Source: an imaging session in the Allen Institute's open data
# Fast motion quiets a column of mouse visual cortex, except for one thin band

When stripes swept quickly past this mouse's eye, most of the imaged column of primary visual cortex (V1) became quieter than it was in front of a blank screen. Half of 2,834 neurons were suppressed, from layer 1 down to the deepest cells in view. About 250 µm below the surface, however, lay a band of tissue roughly 60 µm thick in which up to one neuron in six did the opposite. These cells responded most strongly to fast stripes, and the band still signalled the direction of the fastest motion when the cells above and below had largely stopped.

An experiment that imaged only the upper 200 µm, or used only slow stripes, would have missed the band. What follows comes from one hour in one animal.

## The circuit and the experiment

Visual signals from the thalamus enter V1 mainly in layer 4 and the lower part of layer 3. They spread to the rest of layers 2 and 3, which send them on to other visual areas. Inhibitory neurons are recruited at each step, so a stimulus can lower a cell's firing as well as raise it.

The mouse was a four-month-old male. Its neurons, excitatory and inhibitory alike, carried the calcium indicator jGCaMP8s, tethered to ribosomes to concentrate it in cell bodies. The two classes cannot be told apart here. A two-photon microscope followed eight stacked planes, each 400 µm wide, at depths from 35 to 320 µm, about 9.5 times a second. Activity is given as ΔF/F, the percentage rise in a cell's fluorescence above its baseline.

The mouse had no task and was free to run, which it did 13% of the time. It saw striped gratings of one width drifting in eight directions, each for 2 s, with 1 s of grey between them. In one kind of block the contrast varied from 5% to 80% at a drift rate of 1 Hz, meaning one stripe cycle per second. In the other, contrast stayed at 80% and the rate varied from 1 to 15 Hz, or 25 to 375 degrees per second. Each kind ran once in each half of the session. Among the 1,120 trials were 28 blanks, which give the grey-screen level used below. "Fast" means 8 or 15 Hz.

The familiar properties of V1 were present. At 1 Hz and high contrast, 64% of neurons distinguished among the directions, and 26% still did so at 5% contrast. Among reliably driven cells the most common preferred rate was 1 Hz.

## 1. Fast gratings suppress half the neurons

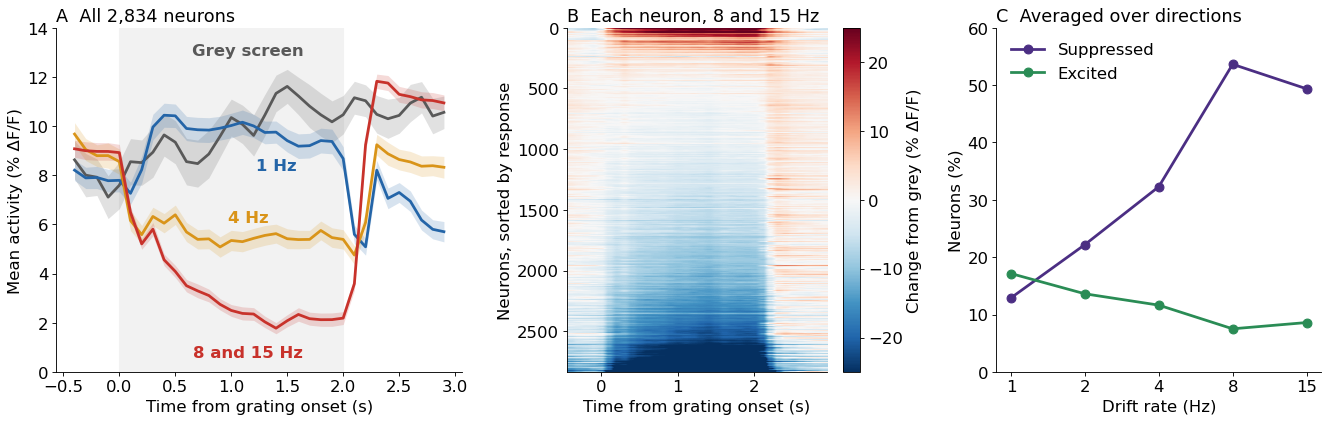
The column was usually busy when there was nothing to see. Mean activity was 10.0% ΔF/F on blank trials and 10.5% during a six-minute grey interval, although only 2.4% in the 20 s before the very first grating. No contrast or drift rate, averaged over the session, lifted the population above the blank level. Slow gratings redistributed activity, exciting some cells and suppressing others, and left the mean at 7.4–9.7%.

Faster gratings removed activity (panel A, where shading marks the grating). The mean fell to 7.5% at 2 Hz, 5.6% at 4 Hz, 2.4% at 8 Hz and 3.3% at 15 Hz. Calcium events, a rough proxy for firing, dropped by about 60% during fast gratings. In all, 52% of neurons were significantly suppressed (38% judged by events) and 9% were excited, against chance levels of under 1% and about 3%.

The suppression held across directions: 93% of suppressed cells fell below their grey level for all eight. It reached 25% of neurons at 83 µm, 76% at 320 µm, and 56% of the sparse cells in layer 1. The neurons most active on grey lost the most. That dependence probably explains part of the depth gradient, because a nearly silent cell has little calcium signal to lose.

Running did not cause the effect, since the same 52% were suppressed on trials with the mouse still. Nor did the tissue simply dim. In uncorrected fluorescence the suppressed cell bodies lost four times as much signal as their surroundings, while some of their neighbours brightened. The fall began within about a tenth of a second and reversed within 0.3 s of the grating's end, too quickly for a change in blood flow.

One possible mechanism is that fast input still recruits inhibition after it has stopped exciting most cells effectively. Parvalbumin interneurons, which are quick and broadly tuned, would suit that role. Yet the column showed no obvious population of such cells switching on: between 83 and 165 µm only 4% of neurons were excited, and most of those were sharply tuned. Either calcium reported those interneurons poorly, or they lay elsewhere, or the column lost a background excitatory input.

## 2. Cells that prefer fast motion lie in a thin band

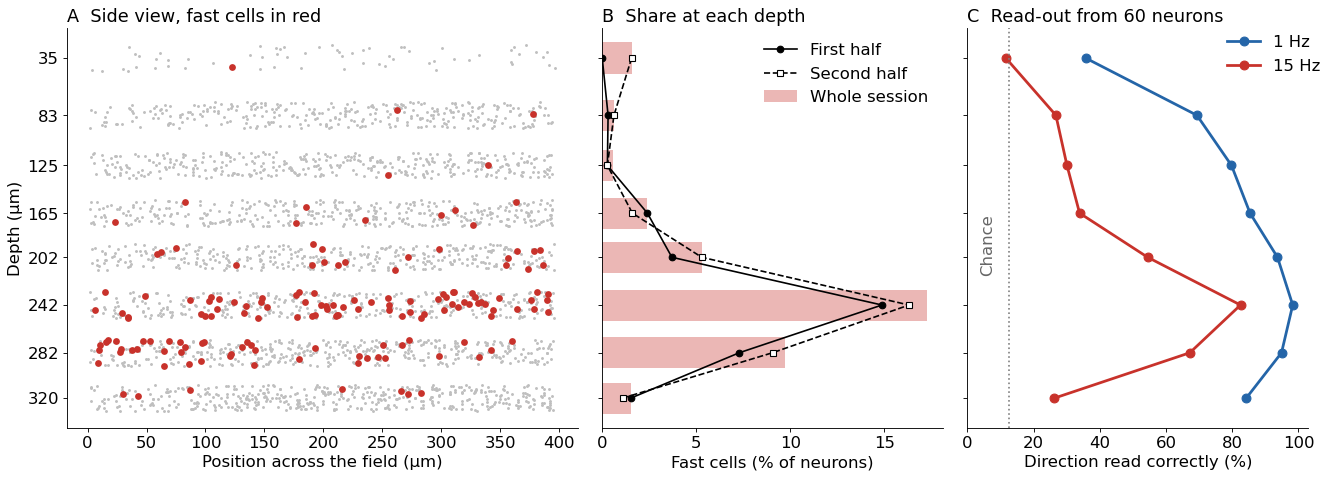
A group of 157 neurons, 5.5% of the total, responded to fast gratings significantly more than to either grey or 1 Hz gratings. I call them fast cells (panel A, where each plane's cells are scattered vertically for visibility). Shuffled trials yield about two such cells. Of those picked out in the first half of the session, 96% still favoured fast over slow gratings in the second.

Fast cells were nearly absent from upper layer 2/3, numbering 4 among 686 neurons at 83 and 125 µm. Their share rose to 5% at 202 µm and 17% at 242 µm, then fell to 10% at 282 µm and 1.5% at 320 µm. Two planes holding 31% of the neurons contained 74% of the fast cells. Judging each reliably driven cell by its single best grating gives the same picture: 40% preferred a fast rate at 242 µm, compared with 5–9% at 83–165 µm and 7% at 320 µm.

The band crossed the whole field, tilted by about 6°, as a layer would be if the cortex lay slightly askew to the microscope. It was centred near 250 µm and was about 60 µm thick at half its peak density. With planes 40 µm apart, anything from 30 to 80 µm is plausible. Within it, fast cells were a minority mixed among slow-preferring and suppressed neighbours. Excitation there nearly balanced the losses: at 242 µm, calcium events during fast gratings stayed at 90% of the grey level, while every other plane fell to 23–46%.

Which layer is this? O'Herron and colleagues (2020, eNeuro) placed the border of layers 3 and 4 near 300 µm and the top of layer 2 near 120 µm. Here layer 2 was already dense at 83 µm, so the layers probably sat some 40 µm shallower. Cell bodies were also smallest at 282 µm, as expected of layer 4. My best guess is that the band occupies the bottom of layer 3 or the top of layer 4, where it could sample a fast thalamic input directly. No anatomical marker confirms this.

## 3. The band keeps a direction signal that fades elsewhere

The direction of a slow grating could be read from almost any depth (panel C above). Sixty randomly chosen neurons identified which of eight directions had been shown, on held-out 1 Hz trials, 80% of the time at 125 µm, 98% at 242 µm and 84% at 320 µm. Chance is 12.5%. At 8 Hz, accuracy was about 90% in the band and about 50% above and below it. At 15 Hz it was 30%, 82% and 26% at the three depths. Even then, cells outside the band conveyed the stripes' orientation about 60% of the time, against 25% by chance.

The deepest plane was noisier than the others, but its good performance at 1 Hz shows that poor image quality cannot by itself explain its failure at 15 Hz. The band's advantage also extended beyond the cells labelled fast. Without them, neurons at 242 µm still scored 72%. The fast cells are therefore probably the extreme of a graded population.

Cells reliably driven above grey by some grating made up 56% of neurons at 242 µm, 25–29% at 83–165 µm and 21% at 320 µm. For slow gratings, counting any significant modulation, the differences were much smaller: 88%, 73% and 77%. That broadly fits O'Herron and colleagues, who found responsiveness to slow gratings rising with depth and staying high into layer 4 in anaesthetised mice.

If the fast signal enters at the band, it spreads only weakly to the cells 100 µm above. Higher visual areas of the mouse are known to specialise in fast or slow patterns (Han and colleagues, 2022, Nature Communications). The band could supply the fast ones, although nothing here shows where its axons go.

## 4. Fast cells keep orientation but lose much of their direction preference

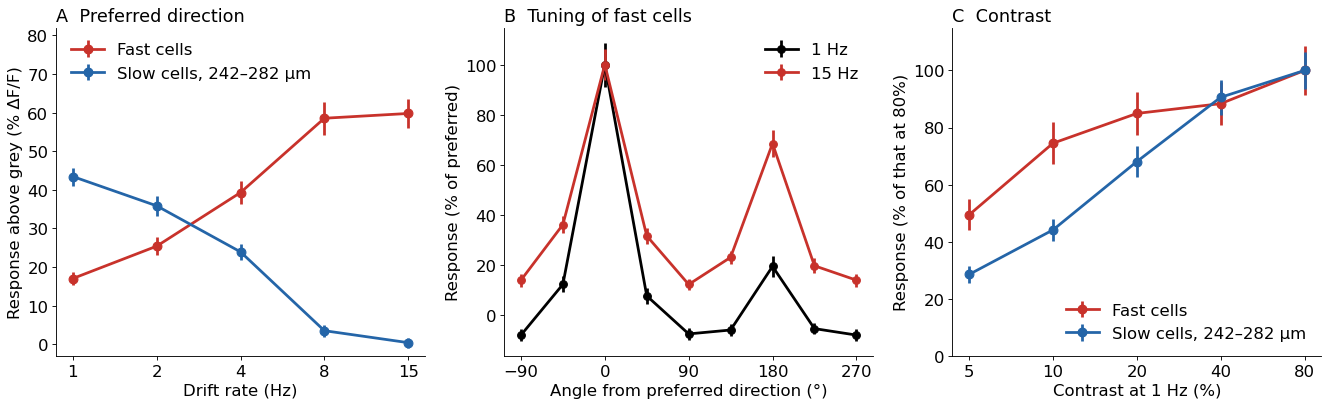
At their preferred direction, fast cells responded with 17% ΔF/F above grey at 1 Hz and 60% at 15 Hz. For 90 of the 157, the best rate was the highest one tested, so their true optimum may be higher still. Slow cells, the reliably driven neurons that preferred 1 or 2 Hz, ran the opposite course in the same planes, from 43% to nearly zero. Fast cells were also quiet on the long grey screen, averaging 4% against 11% for other neurons.

They were not simply flicker detectors. At 15 Hz, stripes at right angles to the preferred orientation evoked only about 13% of the best response. Their preferred orientation was stable across speeds, differing by a median of 6° between slow and fast gratings among cells tuned at 1 Hz. Preferences covered all eight directions about evenly. Such sharp tuning suggests excitatory neurons, since most parvalbumin cells in mouse V1 are broadly tuned.

Their sense of direction faded with speed. Motion opposite to the preferred direction evoked 19% of the best response at 1 Hz, 36% at 4 Hz, 47% at 8 Hz and 68% at 15 Hz. At 15 Hz the screen moved the stripes in quarter-cycle jumps, which may weaken the direction cue, but the decline began well below that rate. Direction selectivity is generally thought to arise from a delay between inputs that view neighbouring points in space. A delay suited to slow motion would fall out of step at high rates, while the spatial layout that gives orientation tuning would be unaffected.

Fast cells also saturated early with contrast. At 5% contrast they already gave 49% of their high-contrast response, against 29% for slow cells at the same depths. They responded about twice as much to these faint stripes as slow-preferring neighbours that matched them at high contrast, 12% against 6% ΔF/F. High speed combined with early saturation recalls the magnocellular pathway of primates, though that is only an analogy.

## 5. At 15 Hz, a stronger band response goes with a quieter column

On 15 Hz trials with the mouse still, a larger than usual response in the fast cells went with lower activity in the suppressed cells. The correlation was −0.53 after allowing for the direction shown, and −0.32 in uncorrected fluorescence. It appeared in both halves of the session and extended to suppressed cells at 165 µm and above.

The link was confined to that rate. At 1–4 Hz the two groups rose and fell together, with correlations near +0.5. At 8 Hz, where suppression was deepest, they were unrelated (+0.02). This gives little support to the idea that fast cells themselves silence the column. My guess is that both groups follow an input that keeps up with 15 Hz better on some trials than on others, perhaps as alertness varies.

## 6. Slow gratings leave a lull, and fast gratings leave none

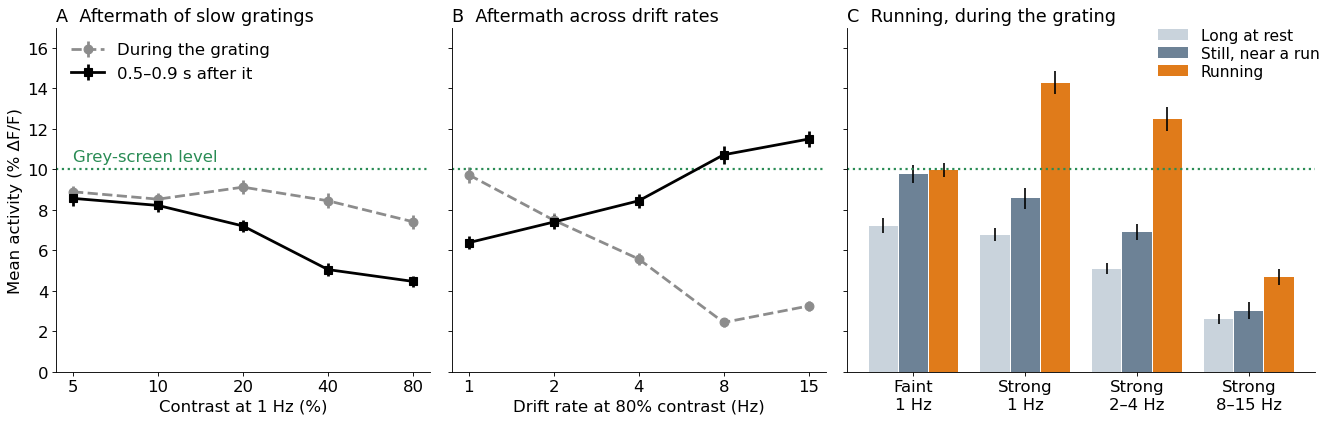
The gratings that suppressed the column most had the least lasting effect (panels A and B). Within 0.3 s of the end of a fast grating, mean activity jumped from about 2% to 12% ΔF/F, and then settled near the grey level. About 16% of all neurons overshot their grey level at that moment without having been excited by the grating itself.

After a strong 1 Hz grating, activity instead fell. Between 0.5 and 0.9 s later it averaged 5.4%, about half the grey level: 4.5% in the contrast blocks and 6.4% in the drift-rate blocks. The lull deepened with contrast, from 8.6% after the faintest gratings. When the next trial was blank or very faint, the lull could be followed for about 2 s. It was equally deep in running and stillness.

This was more than fatigue in the cells that had fired. Some 1,400 neurons that 1 Hz gratings did not excite were held at about 6% during those gratings and stayed there afterwards. After fast gratings they recovered to 14%, their grey level. The lull was a property of the network or its inputs.

It carried into the next trial. With the mouse still, slow cells reached a level about 15% lower for their preferred direction after a high-contrast grating than after a faint one. They reached roughly 10% higher after a fast grating than after a slow one. These differences mostly reflected where the cells started, since the rise itself barely changed. Repeating the same direction brought no detectable extra penalty: responses were 0.96 of their usual size on 33 repeats and 0.93 after a change of direction. One comparison among several hinted at priming, with slow cells responding about 30% more when a fast grating had just moved the same way, but it rests on nine trials.

These time courses suggest two mechanisms. The suppression during fast motion behaves like a brake held only while the input lasts. The lull did not track total firing, which was no higher for strong gratings than for faint ones. It could reflect lingering inhibition, or adaptation in the retina or thalamus. In either case, the second of grey before a grating was no neutral baseline.

## 7. Running boosts responses but does not lift the suppression

Running was the one condition in which strong gratings raised the column clearly above its grey level (panel C above), which stayed near 10% during runs. During strong 1 Hz gratings, mean activity was 6.8% after a long rest, 8.6% when the mouse was still but within 30 s of a run, and 14.3% while it ran. Running was concentrated early in the session, but a boost for strong gratings of 1–4 Hz appeared in all eight separate episodes. Slow cells' preferred responses grew about 1.7-fold over their still level, and fast cells' about 1.5-fold.

The neurons suppressed by fast gratings shared in this boost when the grating was slow, rising from 7.7% in nearby still trials to 14.5%. Under fast gratings they stayed at about zero, near the floor of the signal, whether the mouse ran or not. Locomotion is known to weaken the suppression that large stimuli produce in V1 (Ayaz and colleagues, 2013, Current Biology). That could explain the boost at 1 Hz. The suppression by fast motion is either much stronger or of a different origin.

Faint gratings behaved differently again. Activity was 10.0% during running and 9.8% in nearby stillness, but 7.2% after a long rest. It appeared to follow a slow state of alertness surrounding the runs more than movement itself. Millman and colleagues (2020, eLife) found that locomotion especially enhanced low-contrast responses in layer 2/3, whereas in this mouse the effect of running as such was largest at high contrast. No pupil or eye measurements were available, so alertness is an inference.

## What remains open

This session shows a column that responds to fast motion with broad suppression and a narrow, depth-specific band of tuned excitation. Both appeared in each half of the hour, and the planes drifted by less than 4 µm. It cannot show whether the band extends across V1, occurs in other mice, or persists for stripes of other widths. The most useful next fact would be the molecular identity of the fast cells, which would show whether they are a distinct cell type or ordinary neurons placed where a fast input ends.

